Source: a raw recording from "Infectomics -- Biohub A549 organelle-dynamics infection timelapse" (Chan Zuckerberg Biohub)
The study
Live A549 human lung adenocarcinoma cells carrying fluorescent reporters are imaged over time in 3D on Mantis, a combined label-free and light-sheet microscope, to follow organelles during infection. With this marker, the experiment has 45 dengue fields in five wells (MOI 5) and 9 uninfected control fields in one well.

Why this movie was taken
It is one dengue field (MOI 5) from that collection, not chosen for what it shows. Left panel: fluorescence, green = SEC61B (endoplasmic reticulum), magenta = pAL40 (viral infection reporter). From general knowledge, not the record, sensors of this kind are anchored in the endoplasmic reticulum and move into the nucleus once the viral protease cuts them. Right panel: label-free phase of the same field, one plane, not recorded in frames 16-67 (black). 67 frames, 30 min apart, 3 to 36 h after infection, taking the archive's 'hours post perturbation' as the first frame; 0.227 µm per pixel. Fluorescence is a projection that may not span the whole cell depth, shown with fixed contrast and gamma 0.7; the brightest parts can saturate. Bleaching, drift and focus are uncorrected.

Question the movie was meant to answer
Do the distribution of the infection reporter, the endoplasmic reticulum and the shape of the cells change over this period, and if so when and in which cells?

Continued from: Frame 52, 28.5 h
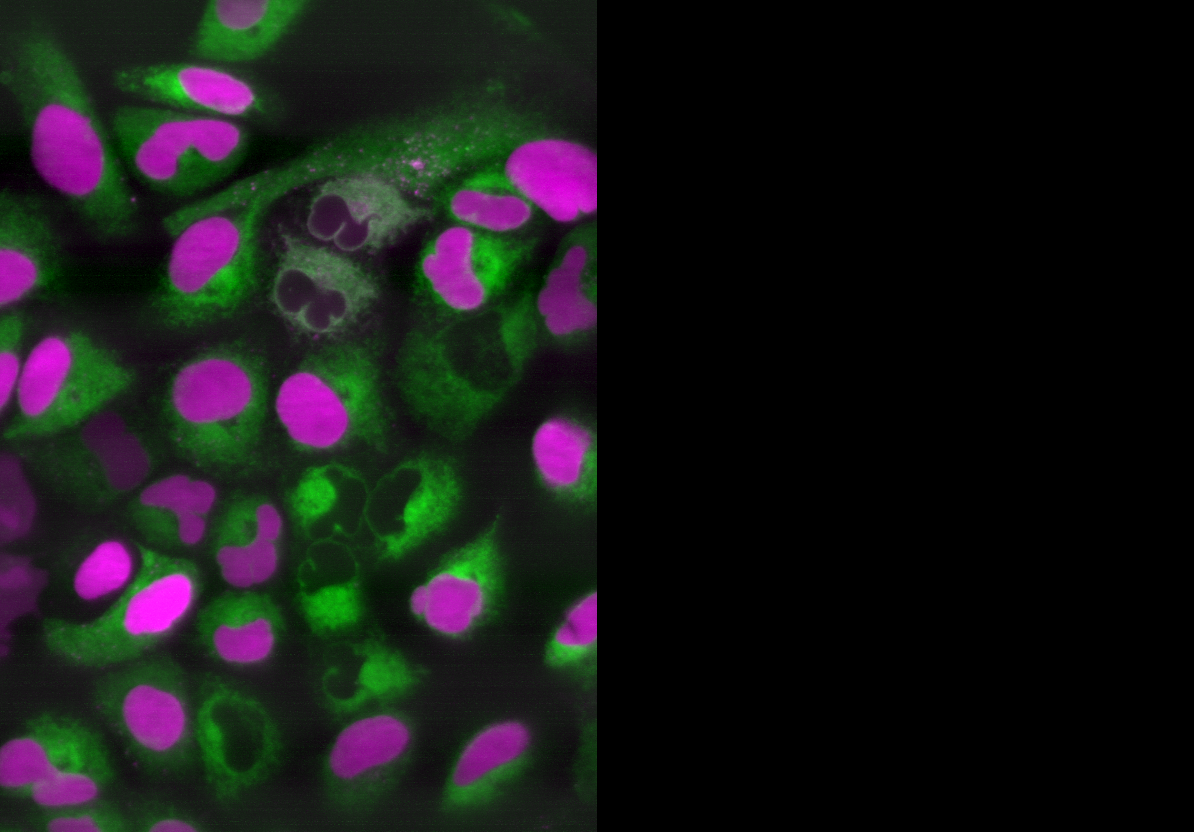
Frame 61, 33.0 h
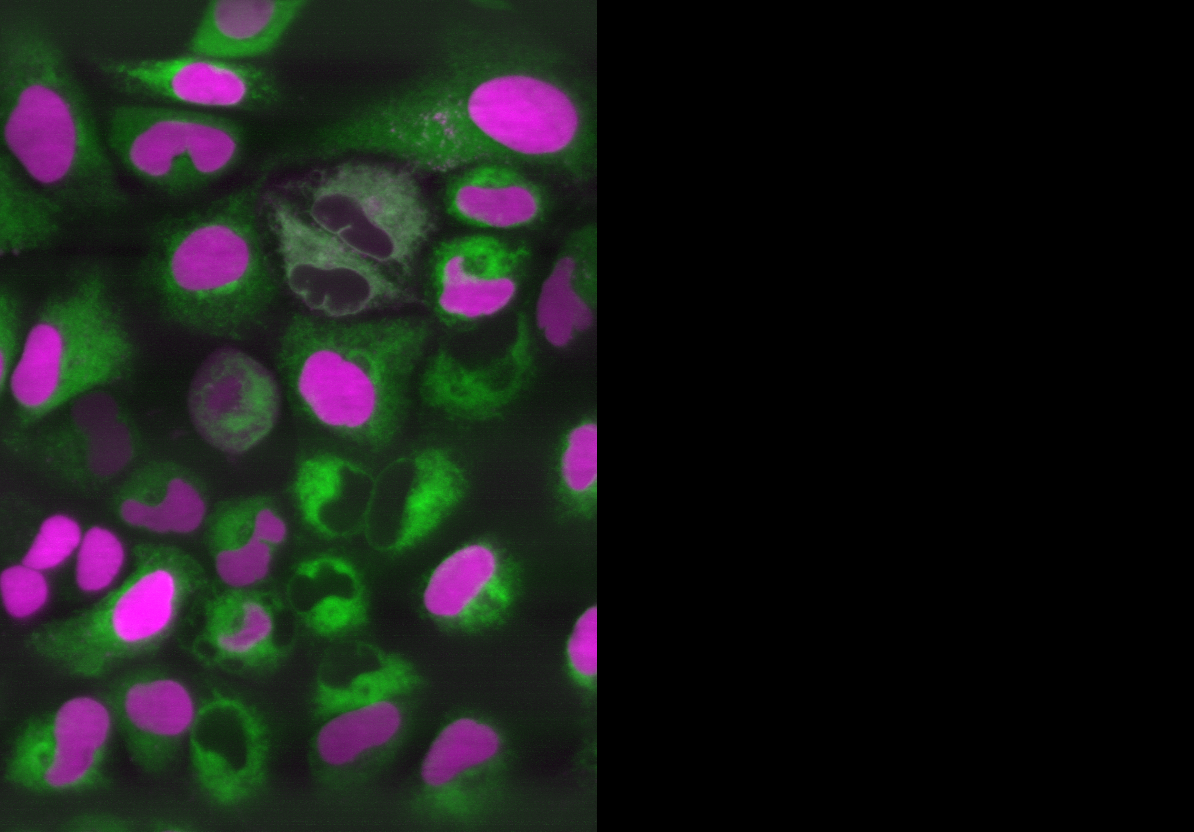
Responders are still able to divide late in this period while keeping their cleaved pAL40. The two ragged left-edge bodies became compact, strongly pAL40-positive nuclei by 29 h, confirming division rather than death. One of the paired central responders, born at 7.5 h and loaded through 32 h, loses its nuclear outline at 32.5 h: ER wraps in whorls around a central zone and pAL40 spreads through the cell, which is compact and round at 33 h. This fits nuclear envelope breakdown in mitosis about 25 h after its own birth, close to an ordinary A549 cycle, so pAL40 release has not stopped this cell from completing one; its outcome is not yet visible.

The central daughters spread against each other by 31 h and still exclude pAL40, so even contact with strong responders has not led to detectable release. SEC61B now traces thin folds into their smoother nuclei, supporting envelope invagination rather than vacuoles.

Shape changes remain individual: two lobed responder nuclei round or elongate, while another bends around a dense ER mass. One small left-central responder is different: its nucleus shrinks from about 31 h and dark, ER-bordered pockets surround it by 33 h, possibly vacuolation and early damage.

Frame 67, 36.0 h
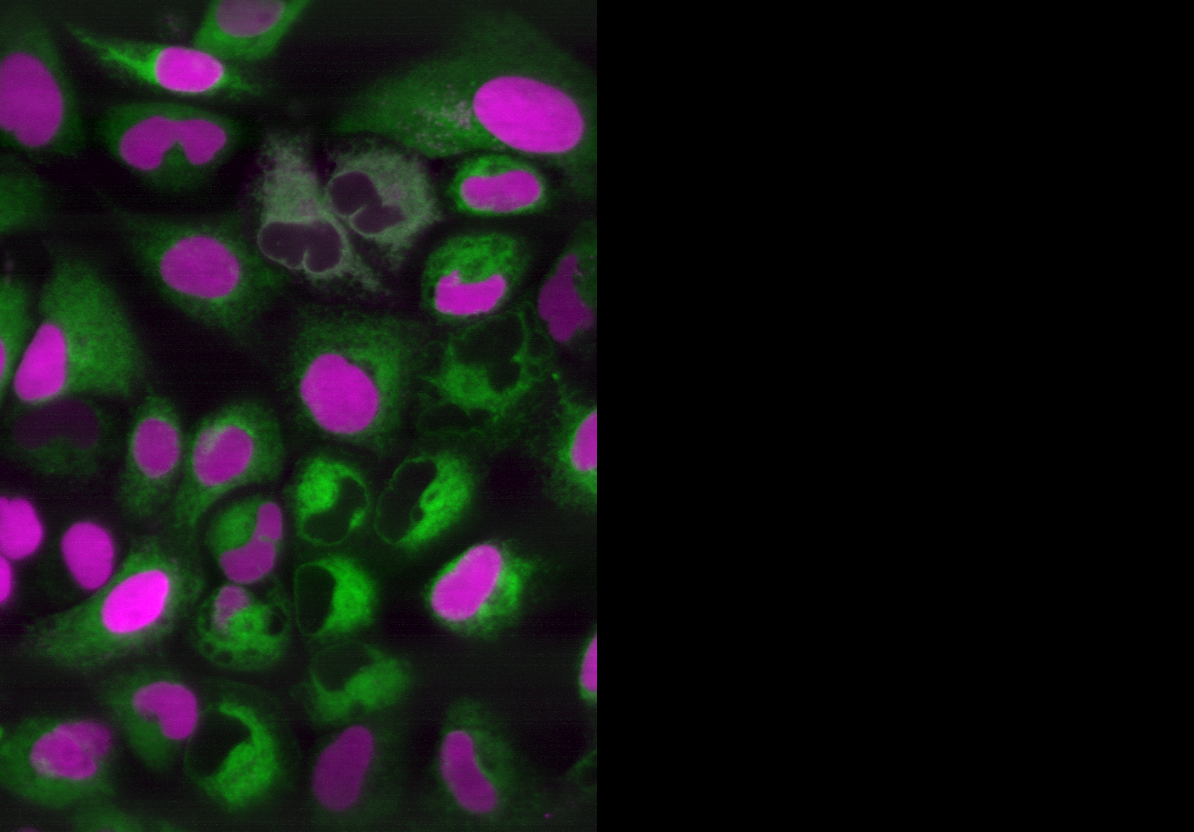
Dividing and dying responders now appear side by side. The rounded cell splits by 33.5 h, and both daughters concentrate pAL40 in their nuclei by 34 h, confirming mitosis and rapid re-import. Just below them, a lobed responder still has a complete, pAL40-filled nucleus at 33.5 h, then collapses within one 30 min step to a shrunken pAL40-positive fragment with ER granules at 34 h, is faint debris by 34.5 h and is almost gone by 35 h. That speed suggests death, probably with detachment; one case cannot show that the virus caused it.

The small vacuolated responder persists: its pAL40-positive nucleus fades by 34.5 h and returns beside the ER mass by 36 h. Its earlier "shrinkage" may therefore have been partly movement out of the projection. A pAL40-negative cell right of centre opens its ER into lacy strands around dark spaces from about 35.5 h, so this change does not track reporter release; it comes too late to be explained by the drop in background haze at 33.5 h.

The central daughters still exclude pAL40 at 36 h. Across the movie, relocation is widespread but cell-specific, and uninfected fields stay without it to 36 h, which ties it to infection of the culture; ER and shape changes remain individual.

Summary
SEC61B marks the ER, where dengue translates its genome and its protease cuts the viral polyprotein. If pAL40 works like published sensors, protease activity would release it from the ER into the nucleus. At 3 h it is mainly cytoplasmic, with weak haze in many nuclei, as in uninfected cells. The right-hand cell's nucleus rises slightly by 4 h, then climbs in earnest from about 7 h; by 10 h three nuclei are strongly loaded. Loaded nuclei number about 6 at 9 h, 17 at 12 h and 22 at 15 h, while the cytoplasmic pool fades. Late responders catch up by 19.5 h, and the count then changes little. This timing fits a similar sensor in dengue-infected U2OS cells, with onset near 8 h and half-maximum near 14 h [PMC9640912].

Cells divide throughout, and the latest clear division, at 32.5-34 h, is of a responder born at 7.5 h. Dividing responders spread pAL40 through the cell, and some daughters regain it within 30 min, as expected of a soluble, importable fragment. The large cell beside the puncta-rich cell divides at 20-21 h, yet its daughters exclude pAL40 through 36 h, consistent with uncleaved, tethered reporter. One left-central nucleus, modestly positive at 12 h, fades afterwards. Death is limited: one probable case follows ER granulation at 23 h, and another collapses between 33.5 and 34 h.

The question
The reporter part is answered. Its distribution clearly changes in most pAL40-expressing cells, clearly from about 7 h in the first responders and widely by 12-15 h; compare 3, 10 and 19.5 h. Three uninfected fields show no such wave through 36 h, and two other dengue fields do, so relocation follows infection of the culture, although no field identifies viral protein in single cells. The central daughters are the clear exception at 28.5 and 36 h. The SEC61B-rich, pAL40-poor cells cannot report infection.

ER and shape changes are real but individual: one-sided ER in several daughters from about 12 h, and vacuole-like spaces at 33-36 h. Lobed nuclei are present from 3 h and are common in uninfected fields, so they are not an infection sign here. SEC61B signal falls in dengue and uninfected fields alike, as bleaching would produce, so the ER brightening reported with another sensor [PMC9640912] is not seen here. Division accounts for much of the rounding. Phase is missing after 10 h, which limits judgement of cell outlines and death.

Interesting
1. Several daughter nuclei become strongly lobed, with ER massed on one side, and some later smooth out. Lobing also occurs before any reporter release and in uninfected cells, so dengue is not required; faulty nuclear reassembly, ER crowding, SEC61B overexpression or light stress could contribute. I am fairly sure of the shapes but unsure of the cause. Lamin and DNA markers in uninfected cells, at varied SEC61B levels and light doses, would test this.

2. The central lineage excludes pAL40 even after mitosis and beside strong responders, while a similar neighbouring cell relocated it by 15 h. The lineage may be uninfected or restrict replication, or its reporter may be defective. The exclusion is clear, but the reason is not. Staining this field for NS3 and double-stranded RNA, then testing the reporter with expressed protease, would separate these.

3. Cytoplasmic pAL40 puncta almost vanish: across this field about 13% remain at 24 h and under 2% at 36 h, most visibly in the puncta-rich cell. Uninfected fields lose puncta too, but keep 45-60% at 24 h and about 14-32% at 36 h. Bleaching or turnover therefore explains part of the loss, and infection probably speeds it, perhaps because puncta are a cleavable reserve or are no longer replenished once new reporter is cut. Confidence is good for the difference and low for its cause. LysoTracker, a protease inhibitor and a cleavage-site mutant would help.

